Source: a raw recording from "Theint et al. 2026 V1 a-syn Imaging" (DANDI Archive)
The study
Lewy body dementias involve alpha-synuclein aggregates in cortical neurons and impaired visual perception. The authors inject primary visual cortex (V1) of Thy1-jRGECO1a mice with alpha-synuclein pre-formed fibrils, which seed aggregates, or a control solution, and image the awake mice through a cranial window over the following months. They ask how this pathology affects spontaneous and visually evoked neuronal activity.

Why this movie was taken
It is one of many recordings across mice and time points, not chosen for its content. Mouse 308, awake and head-fixed before a black screen, 4 months after injection; fibrils or control is not stated. Upper layers of V1, 200 µm deep. jRGECO1a brightens in neurons and their processes when they fire; it does not report aggregates. Left: fluorescence, fixed contrast. Right: same field, dF/F against each pixel's 30th percentile in this clip, 0% black to +60% white; faint flickering grain is photon noise. Pixels 1.1 µm. Excerpt of 600 of 3000 raw frames (10 Hz), 4 averaged per frame: 150 frames, 0.4 s apart, 0 to 59.6 s. Smoothed and rigidly aligned (largest shift 15 raw px); motion in depth remains and bleaching is uncorrected. No stimulus during the clip. Picture may be rotated or mirrored.

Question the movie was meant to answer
What spontaneous calcium activity, if any, occurs in this field, where and when?

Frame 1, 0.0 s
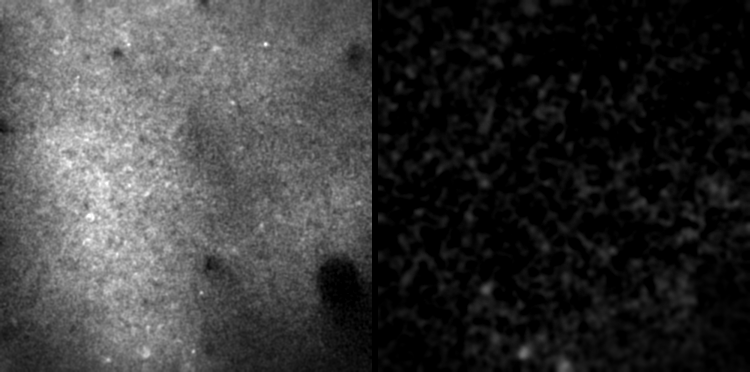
This is layer 2/3 of mouse visual cortex, where pyramidal neurons sit in a dense felt of dendrites, axons and synapses. Thy1 drives jRGECO1a mainly in excitatory projection neurons, more strongly in layer 5 than in layer 2/3 (PMC6181368). When one fires, calcium enters through voltage-gated channels and the indicator brightens within tens of milliseconds. In these mice its signal then halves in about 0.15 s under light anaesthesia (PMC6181368), so a single burst should be largely gone within a few tenths of a second. Here the neuropil supplies most of the fluorescence, as a diffuse haze with few clearly outlined cell bodies. The small bright puncta are probably indicator accumulated in lysosomes, a known trait of jRGECO1a (PMC4846379), though cut processes or boutons are possible. Blood vessels carry no indicator, so the large dark oval and smaller dark spots are probably vessels in cross-section, and the broad dim band is probably the shadow of a vessel nearer the surface.

With no stimulus, any firing must come from recurrent and long-range input, shaped by arousal and movement. Fibril-seeded pathology might alter that balance, but this mouse's treatment is unstated and aggregates are invisible here.

At this moment the network is near its baseline. The dF/F map shows mostly weak grain, with a few slightly brighter spots near one edge that may be modestly active cells. A faint short streak in the close-up could be a dendrite, but one frame cannot separate it from noise.

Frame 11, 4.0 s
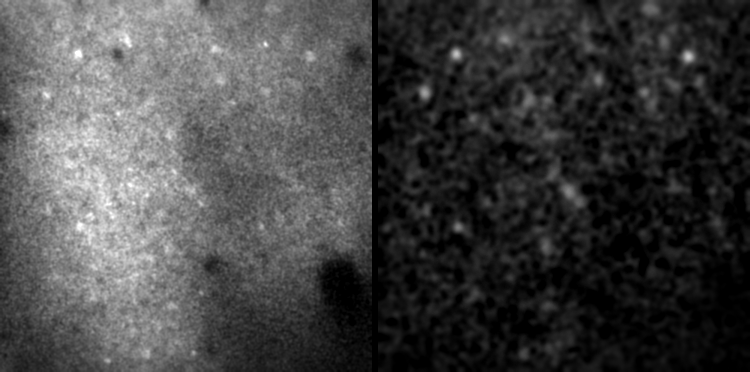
A few scattered neurons now fire briefly and mostly alone, the first clear spontaneous activity in this field. One near the centre, toward the large vessel, flares at 1.6 s and is gone by 2.4 s, and another is bright only at 3.2 s. The strongest flare comes at 3.6 s, in a soma-sized spot within the brightest neuropil, with a faint partner level with it. Fine puncta stay sharp through all three, so the plane was steady, and such brevity suits short bursts of spikes reported by a fast indicator.

At 4.0 s the strongest cell is already fading, and a new group brightens together near the upper corners, with an elongated structure near the centre that may be a soma and the base of its dendrite. Several of these sites had brightened weakly around 1 s and faded by about 2 s, so the same cells seem to be recruited again.

The neuropil lifts slightly at about 1 s and again now, which could mean shared synaptic drive, probably linked to arousal or movement. But the puncta lose about 15% of their contrast at 4.0 s, so a small shift in depth may help reveal this second group. I trust the earlier solitary flares more.

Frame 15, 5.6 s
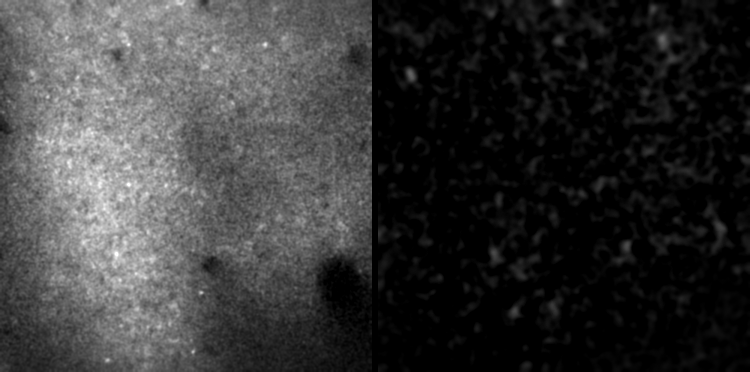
The neurons that brightened at 4.0 s fade one by one, and others take their place, so this looks more like sparse sequential firing than a single population burst. The two near one upper corner are sinking by 4.4 s, while the one near the opposite corner peaks then and is weaker at 4.8 s. A cell near the lower edge flares only at 4.4 s. Another, near the top, appears at 4.8 s, is equally strong at 5.2 s and is a faint trace by 5.6 s. Losses within 0.4 s are what this indicator should show when spiking stops, since its half-decay in Thy1-jRGECO1a visual cortex is only about 0.15 s (PMC6181368). The cell that lasts two frames probably kept spiking across them.

The neuropil rises broadly to about 14% above baseline at 4.8 s and is back to about 3% by 5.6 s, as a brief wave of shared synaptic input, perhaps tied to arousal, might do. However, the fine puncta stay roughly 15% dimmer from 4.0 to 5.2 s and recover by 5.6 s, so a small movement in depth overlaps it. Such shifts affect submicrometre structures far more than somata about 10 µm wide (PMC7318612), so they need not explain the cells, though they could reveal ones just outside the plane.

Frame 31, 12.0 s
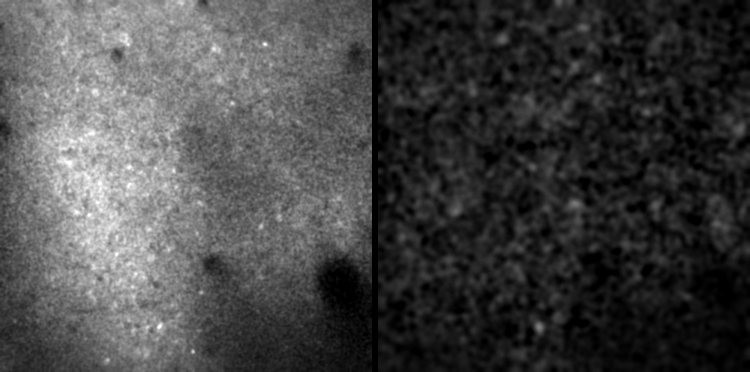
Sparse firing continues, one or a few neurons at a time, while the neuropil dips and recovers. Three separate neurons strengthen from 6.4 to 6.8 s and are gone by 7.6 s. The neuropil sinks to its lowest at 8.0 s and is about 11% higher by 8.8 s. The dip at 7.6 s is deepest in one upper corner and spares the opposite lower one, so a slight tilt is possible. But fine puncta stay sharp in every quarter of the field, which makes a real withdrawal and return of synaptic drive more likely than a change of focal plane.

At 8.8 s a new group appears in the upper field, two of them as rings, as expected for somata whose indicator is kept out of the nucleus. The two rings last to 9.2 s, and since the plane is steady, firing explains them better than refocusing.

The longest event belongs to a neuron near the lower edge: weak at 7.6 s, strong from 10.0 to 10.8 s, lost by 11.2 s and weakly back at 12.0 s. An indicator that halves in about 0.15 s cannot hold such a plateau after one burst, so this cell probably fired for about a second and then stopped. A second cell close to that edge joins it only around 10.0 s.

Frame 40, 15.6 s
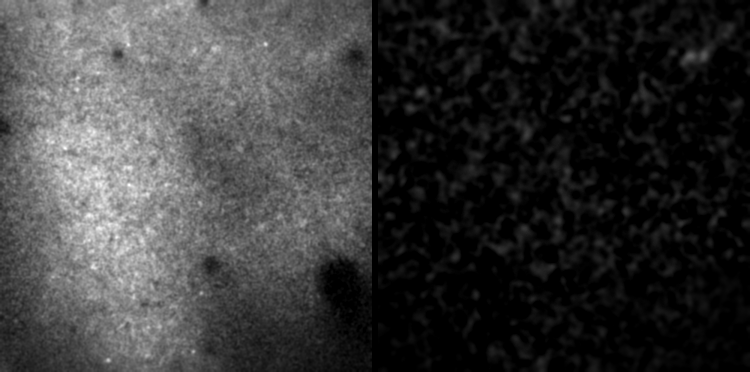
Single neurons give strong, brief bursts, while the neuropil rises regionally and then sinks. A soma in the upper field, away from the large vessel, flares alone at 12.4 s. At 12.8 to 13.2 s the neuropil brightens on the large-vessel side, with a compact spot, perhaps a soma, at its peak, and both fall by 13.6 s, as local shared drive could produce.

At 13.6 s two soma-sized spots light up in the brightest neuropil. One is intense, nearly dark at 14.0 s, intense again at 14.4 and 14.8 s and a trace by 15.2 s. Its partner is strong only at 13.6 s. They occupy the same two places that lit together at 3.6 s, so two resident neurons firing repeated bursts fit far better than a passing fluorescent cell or particle. The surrounding neuropil barely changes and the fine puncta stay sharp, which argues against refocusing, and the gap at 14.0 s is easily resolved by a fast indicator. Shared input or a connection between them could make the two fire together, but two coincidences cannot show that.

The neuropil then sinks to a low level. A ring-shaped soma near the upper edge shows only at 15.2 s. A faint pair elsewhere appears at 15.6 s, when some puncta dim slightly, so it is less certain.

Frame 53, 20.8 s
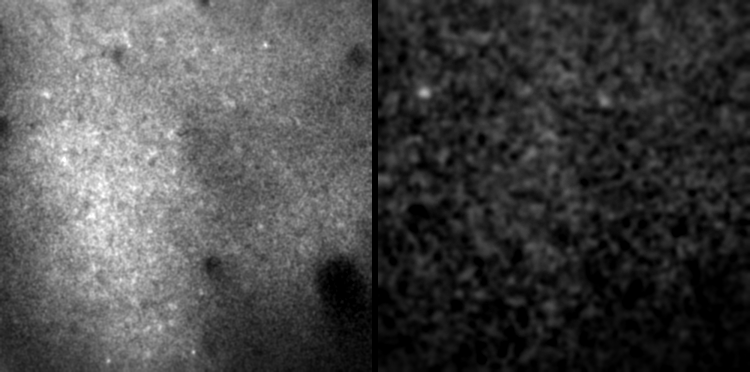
Different neurons fire briefly, one or two at a time, while the neuropil swings up and down around them. A soma beside the lower small vessel builds from 16.4 s to a peak at 17.2 s and fades by 18.4 s, with little neuropil change, which suits a short train of spikes. With it, at 16.8 and 17.2 s, fires the neuron in the brightest neuropil that burst from 13.6 to 14.8 s. Its repeated on-off signal at one fixed place makes it one of the best firing candidates so far.

The neuropil brightens widely at 18.4 to 18.8 s, with a crescent-shaped soma that was already rising at 18.0 s, then falls by 19.2 s, more in the upper field than the lower. Fine puncta hold steady through this, so shared synaptic drive that is uneven across the field fits at least as well as tilt.

At 20.0 s a ring-shaped soma beside the upper small vessel lights up and stays to 20.4 s. The lower-edge neuron that fired at 10.0 s is also strong again, weakening by 20.4 s. Both sites had been active before, so these look like repeat bursts.

By 20.8 s the upper neuropil has risen, two other spots show, several puncta dim, and that vessel's outline softens as thin processes come into view beside it, so a small change of focal plane probably contributes to this last frame.

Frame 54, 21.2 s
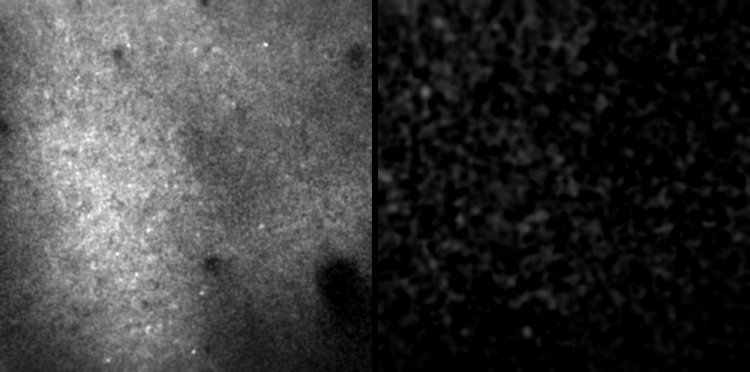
The neuropil on the upper, large-vessel side loses the rise it showed at 20.8 s within one 0.4 s step, while the tissue on the opposite side and lower down dims less. Withdrawal of synaptic drive could do this by itself, since jRGECO1a in these mice halves in about 0.15 s. But the structure changes too. The thin processes beside the upper small vessel fade and its outline sharpens again, while several fine puncta stand out more clearly lower in the field. The focal plane has therefore probably moved back slightly, as brain tissue does when an awake mouse moves, and the fall may mix both causes.

Of the two spots bright at 20.8 s, the one on the large-vessel side sinks nearly into the grain with its surroundings, and the other persists weakly. Both fit neurons whose calcium is clearing after a few spikes, although refocusing would explain them equally well. A faint spot near the lower edge coincides with a bright punctum and is not clear firing. I see no convincing new burst here.

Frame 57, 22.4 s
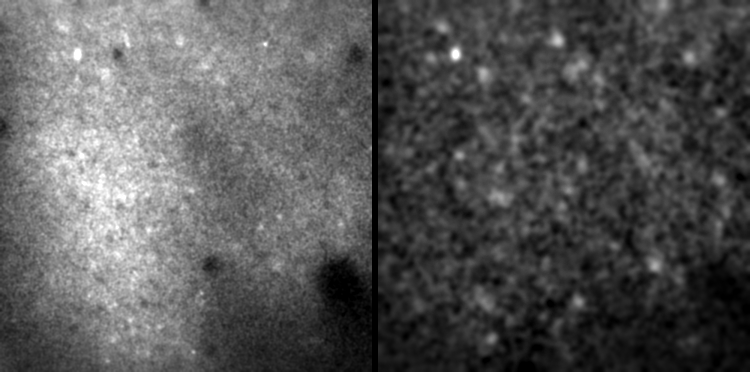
The network goes from its lowest level in this interval to a field-wide rise within 0.8 s, the best candidate so far for a shared population event. The neuropil sinks almost everywhere at 21.6 s, recovers partly at 22.0 s and is raised over most of the field by 22.4 s, least around the large vessel and along the lower edge. Many soma-sized spots and a short streak, perhaps a dendrite, emerge with it, as neurons recruited by common excitatory input, possibly during arousal, would do.

However, the thin process beside the upper small vessel returns as it did at 20.8 s, while the steady upper punctum dims and several lower ones fade. The tissue has therefore probably moved in depth again, which could reveal many of these cells.

The strongest firing candidate is a compact soma near that vessel. It appears at 22.0 s, before most others, and intensifies by 22.4 s, far above its surroundings, as calcium building up during a spike burst would. Its decay will be the test.

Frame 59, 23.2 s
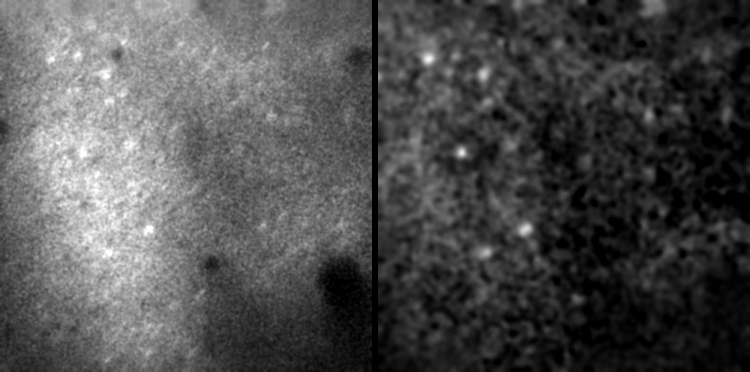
The network stays in its raised state while the tissue moves, so shared activity and displacement now overlap. The neuropil slips only from about 18% to 13% above baseline at 22.8 s and holds near 14% at 23.2 s. The leading soma near the upper small vessel does not vanish: it is still clear at 22.8 s, though blurred, and weaker by 23.2 s. That gradual loss suits a neuron whose spiking wanes, and it outlasts what one burst would leave with an indicator that halves in about 0.15 s.

Yet fine puncta lose more than 40% of their contrast at 22.8 s and about 30% at 23.2 s, across the whole field, the largest movement so far. The smear at 22.8 s shows that the tissue shifted even within that 0.4 s.

At 23.2 s the neuropil is highest on the side away from the large vessel, with about a dozen compact spots, probably somata, most of them on that side. One below the upper small vessel was weak at 22.4 s, lost in the blur at 22.8 s and is now strong. Movement or arousal could recruit such cells by common input, as in other recordings of awake visual cortex where some excitatory neurons fire more during running (PMC5030095). Refocusing could also reveal them together, so the size of any population event stays uncertain.

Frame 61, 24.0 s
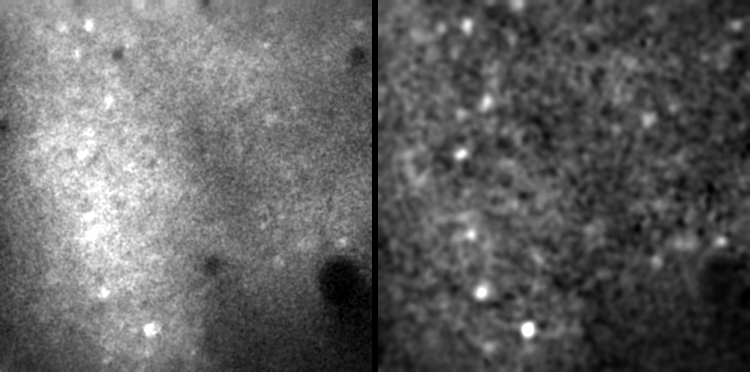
The raised state strengthens, with neuropil reaching about 23% above baseline at 24.0 s, its highest so far, and about twenty soma-sized sites bright at once. A neuron near the lower edge gives one of the better firing candidates. It is absent at 23.2 s, appears at 23.6 s before the neuropil has climbed, and by 24.0 s is the strongest spot in the field, as calcium accumulating during a spike burst would look. A nearby neuron is at most a trace at 23.6 s and clear at 24.0 s, while a soma-sized spot beyond the upper small vessel is bright at both times. Another soma in the brightest neuropil lights up at 23.6 s, and the site below the upper small vessel stays strong throughout, so several cells are holding their activity rather than flashing once.

Shared synaptic drive, perhaps with movement and arousal, could recruit these cells together. But fine puncta remain about a third below their usual contrast, so the tissue is still displaced or moving and some cells may simply have entered the plane. Two lower spots from 23.2 s are gone by 23.6 s, which either a short burst or the movement could explain.

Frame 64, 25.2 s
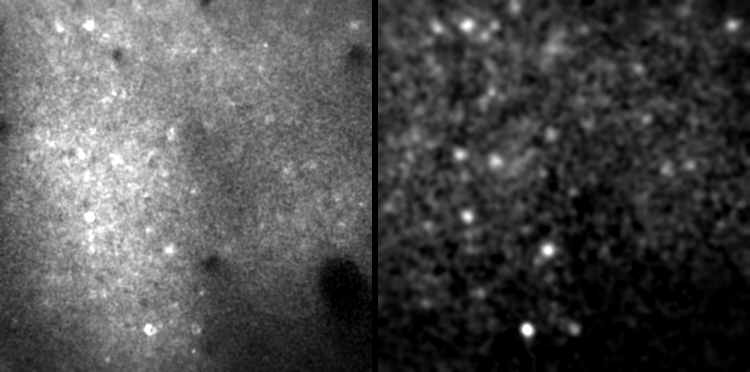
The population becomes more active than at any earlier moment, the strongest candidate for a shared event. About 25 soma-sized sites are bright at 24.4 s, 34 at 24.8 s and 28 at 25.2 s, against about two in a typical steady frame. The neuropil stays near 20% above baseline until 24.8 s and is still about 14% at 25.2 s. Fine puncta were badly blurred at 24.4 s but have regained over 90% of their contrast by 25.2 s, while most of the activity remains. Recruitment by common input, perhaps during a bout of movement, would explain this. Most of these sites had not been active before, however, so a displaced plane may also supply some of them.

The neuron near the lower edge stays strongly bright throughout and resolves as a ring by 24.8 s, as expected for a soma with a dim nucleus. Repeated spikes must be holding its calcium up, since the indicator would clear within a few tenths of a second.

Its neighbour is strong to 24.8 s and weak at 25.2 s. Above them a row of three cells stands out at 24.8 s. Nearby cells are not tripled, so these are not motion copies, and only the uppermost, a soma already bright at 23.6 s, stays clear at 25.2 s. A new spot lower down peaks then.

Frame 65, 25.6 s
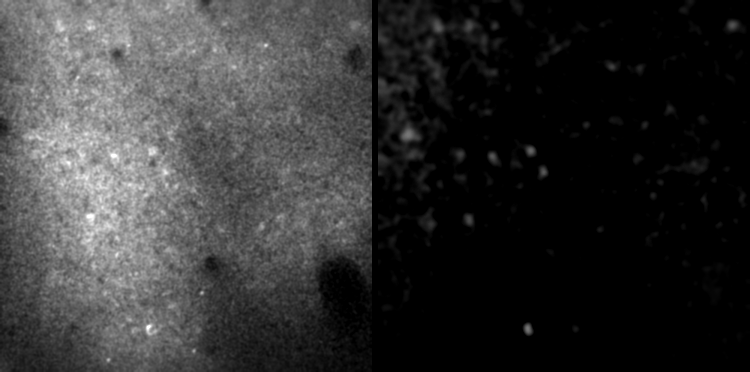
The population episode ends abruptly. About 28 bright sites fall to about six within 0.4 s, and the neuropil drops from about 14% above baseline to slightly below it, the deepest fall so far, sparing mainly the upper corner away from the large vessel. Synchronous withdrawal of synaptic drive can do this, since jRGECO1a in these mice halves in about 0.15 s. Fine puncta are as sharp as at 25.2 s, so a fresh jump in depth is not needed to explain it, although the plane has not fully returned and a lingering tilt may account for the unevenness. The dip below baseline could be neural, or more blood absorbing light after movement, which this recording cannot separate.

A few cells stay active. The neuron near the lower edge dims and its ring becomes a partial crescent, yet it still stands well above its darkened surroundings. The uppermost of the lower row of three also persists, much weaker. Two compact spots near the centre and a broader one near the side edge stand out now that the haze around them has fallen. The cells that survive the shared fall are the more credible examples of self-sustained or separately driven firing.

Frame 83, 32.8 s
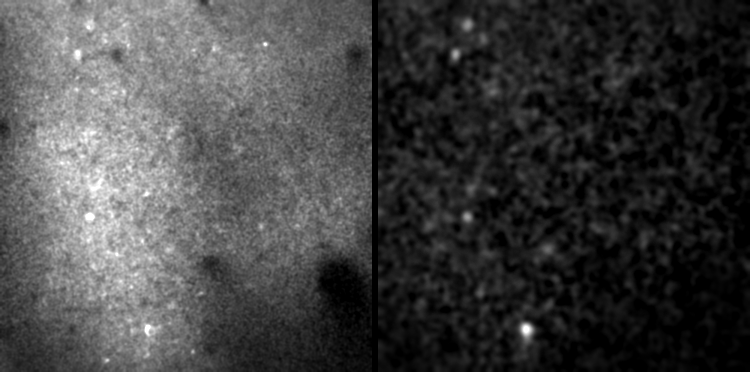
The neuron near the lower edge keeps firing in a long, fluctuating train, the clearest sustained spontaneous activity yet. Its signal is faint at 26.0 to 26.4 s, when the neuropil lies about 8% below baseline, then strong from 27.2 to 30.0 s with a brief dip at 28.4 s. It drops at 30.4 s, returns at 30.8 to 31.2 s, weakens around 31.6 to 32.0 s and is intense again by 32.8 s. It never settles fully to its resting level after 26.8 s. With an indicator that halves in about 0.15 s, this means spiking that waxes and wanes over seconds, not one burst clearing slowly. Fine puncta stay sharp from 26.8 s onward, so refocusing is an unlikely cause.

Other neurons share this lasting, uneven activity. The soma that headed the row of three stays raised in steps. A second soma above it is active around 29.6 to 31.2 s, and one near the centre is raised from 27.2 to 29.6 s. The neuropil regains its baseline by 27.2 s and then wavers by only a few percent, so these cells do not simply follow it. Two spots near the upper small vessel emerge at 32.8 s as the neuropil lifts.

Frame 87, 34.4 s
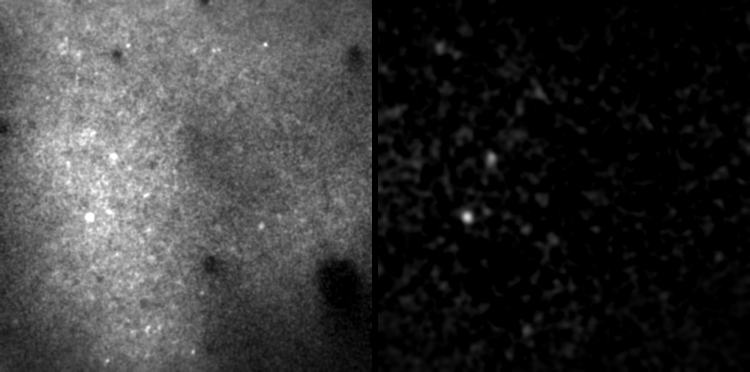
Several neurons fire in a staggered, cell-specific way and then fall quiet one after another. Of the two cells near the upper small vessel, one peaks at 33.2 s and fades from 33.6 s, while its close neighbour keeps climbing to a strong peak at 33.6 s. Their opposite courses under the same raised neuropil suit separate spike bursts better than common motion. A central soma joins at 33.2 to 33.6 s.

By 34.0 s the neuropil drops field-wide by about 5%, the central soma disappears and the peaking cell falls by more than half. The lower-edge neuron declines in steps from 33.2 to 34.4 s, its long train running down. These losses are well within the speed of jRGECO1a in these mice, and the fine puncta keep their contrast, so the cells probably stopped firing as shared drive fell rather than moving out of focus.

Against this fall, the soma that headed the row of three nearly doubles its signal at 34.0 s and remains high at 34.4 s. The soma above it, active earlier around 29.6 to 31.2 s, is bright again. Brightening while the neuropil sinks makes both good evidence of independent firing.

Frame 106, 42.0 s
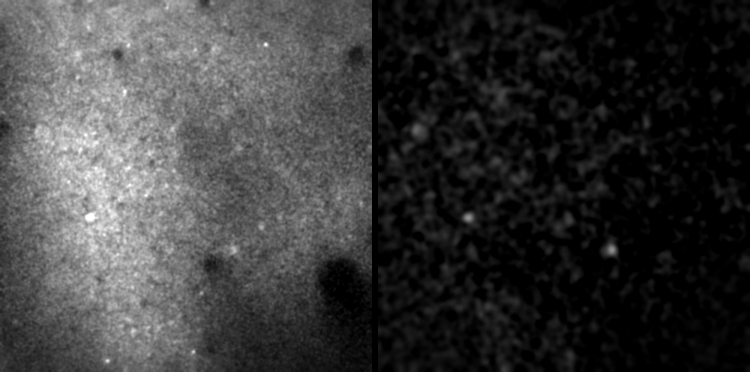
The network is at its sparsest among steady stretches, yet single neurons go on firing. The soma that headed the row of three stays strong until 35.2 s, then falls, is lost at 37.6 to 38.0 s, returns at 38.8 s, weakens and climbs again by 41.6 to 42.0 s. The soma above it fades by 35.2 s, with a weak return at 37.2 s. Because the indicator clears in a few tenths of a second, these ups and downs over seconds must follow spiking that is itself waxing and waning. They do not follow the neuropil, which varies by only a few percent.

The first cell is soma-sized and was a dim ring during most of the first 20 s, so I read it as a neuron with long-lasting, irregular activity, not a fixed bright structure.

At 37.6 to 38.0 s the neuron beside the upper small vessel that peaked at 33.6 s fires again, strongly and alone, and is weak by 38.4 s. At 42.0 s a compact soma beside the lower small vessel flares, at the place active around 17 s, and a rounder one near the side edge brightens faintly. Fine puncta hold their contrast throughout, so refocusing is an unlikely cause of these events.

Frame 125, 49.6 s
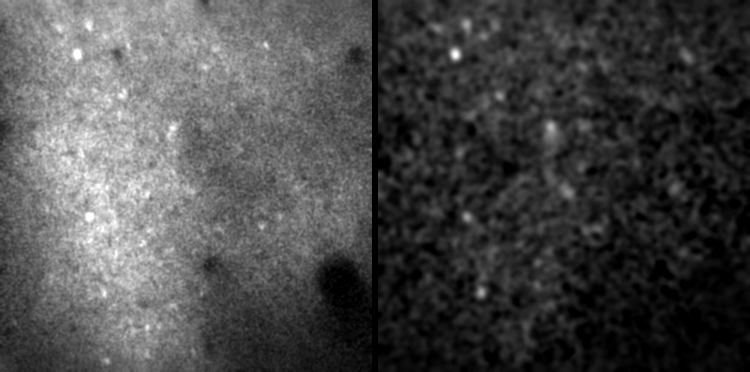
One neuron beside the upper small vessel fires in repeated bursts, matching the lower-edge cell as evidence of recurrent spontaneous activity. It is weak at 43.2 s and silent at 44.4 s, intense at 45.2 to 45.6 s while the neuropil stays low, still active to 46.4 s, nearly silent at 46.8 s, active again at 47.2 to 47.6 s and quiet at 48.0 s. It lies where cells were bright at 4.0, 22.4, 33.6 and 38.0 s, so it is probably the same neuron. Fine puncta stay sharp, and the gaps are too structured for one burst clearing. A close neighbour fires at 42.8 s and again, strongly, at 46.0 to 46.4 s, out of step with it.

The soma beside the lower small vessel is lost after 42.0 s and briefly active again near 44.4 to 44.8 s. An elongated structure above the centre, perhaps a soma with its proximal dendrite, lights up at 48.8 s and is strong by 49.2 s, before any change of plane.

At 49.6 s the neuropil rises field-wide to about 12% above baseline, the vessel-side neuron is strong again and several somata emerge. Shared excitatory drive could recruit them, but puncta lose about 13% of their contrast, so movement probably contributes to this frame.

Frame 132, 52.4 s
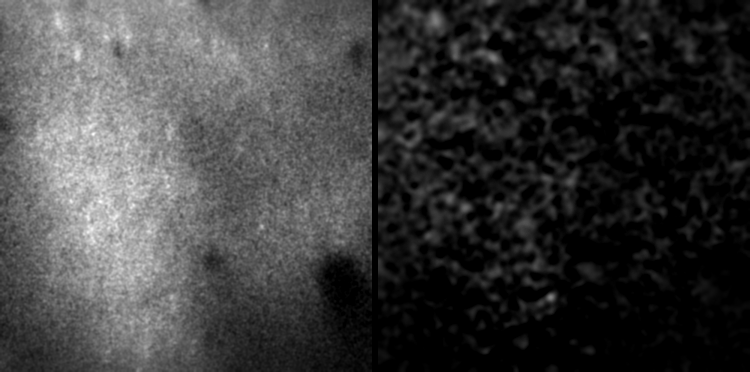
A second raised state peaks at 50.4 s, with neuropil about 16% above baseline, and then declines while the tissue moves. About a dozen somata are bright at 50.0 s. The elongated central structure, perhaps a soma with its proximal dendrite, peaks then and fades, broadening, at 50.4 s. A close pair below it, perhaps neighbouring somata, is strong at 50.0 to 50.4 s; one of them weakens at 50.8 s and returns weakly from 51.2 to 52.0 s. A neuron in the upper corner away from the large vessel is among the brightest at 50.0 to 50.4 s. Common drive during a bout of movement would fit, as at 24 s, but puncta are already about 18% down, so displacement contributes.

By 51.2 s a largely different set stands out, and most are gone by 51.6 s, which short bursts or movement could both produce. The neuron beside the upper small vessel falls silent at 50.8 s, returns strongly at 51.6 s, when the puncta are nearly sharp, and is low by 52.0 s. That speed is normal for this indicator, so it supports another burst. The neuropil sinks first around the large vessel, which suggests some tilt.

At 52.4 s puncta smear and nearly all spots vanish, so this frame cannot show that firing stopped.

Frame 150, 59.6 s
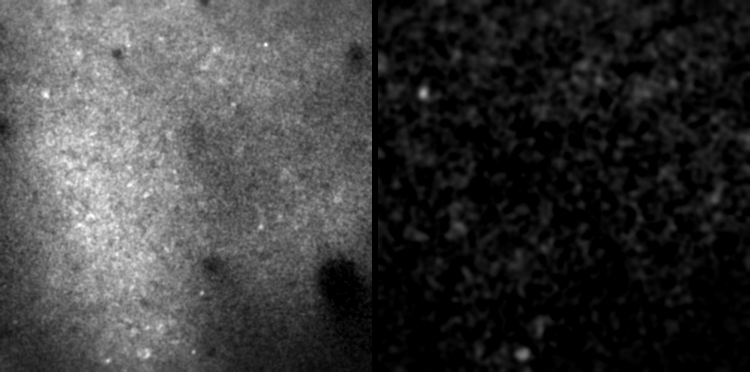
The network returns to sparse activity once the tissue settles. Fine puncta are sharp again by 52.8 s, confirming that the blank frame before it was mainly movement. At that moment several neurons are still bright: one in the upper corner away from the large vessel, the ring-shaped soma beside the upper small vessel and the burst-firing neuron next to it. All fade by about 54 s, so the raised state outlasted the blur.

Single neurons then light up in turn over low neuropil. A soma in the lower field is strong at 54.8 s and gone by 56.0 s. One between the lower small vessel and the large one flares at 56.4 s only. The neuron near the lower edge that fired at 10.0 and 20.0 s is active at 56.8 to 57.2 s and lost by 57.6 s. Puncta stay sharp throughout, so brief spike bursts fit each of them.

At 59.6 s a ring-shaped soma at the lower edge brightens, at the place lit at 0.0, 4.4 and 10.0 s, and so does a compact spot in the upper field away from the large vessel, where a soma flared at 12.4 s. The clip ends before either decay is seen. Overall it shows sparse, repeated firing by scattered neurons, and two busier episodes in which shared activity and movement coincide.

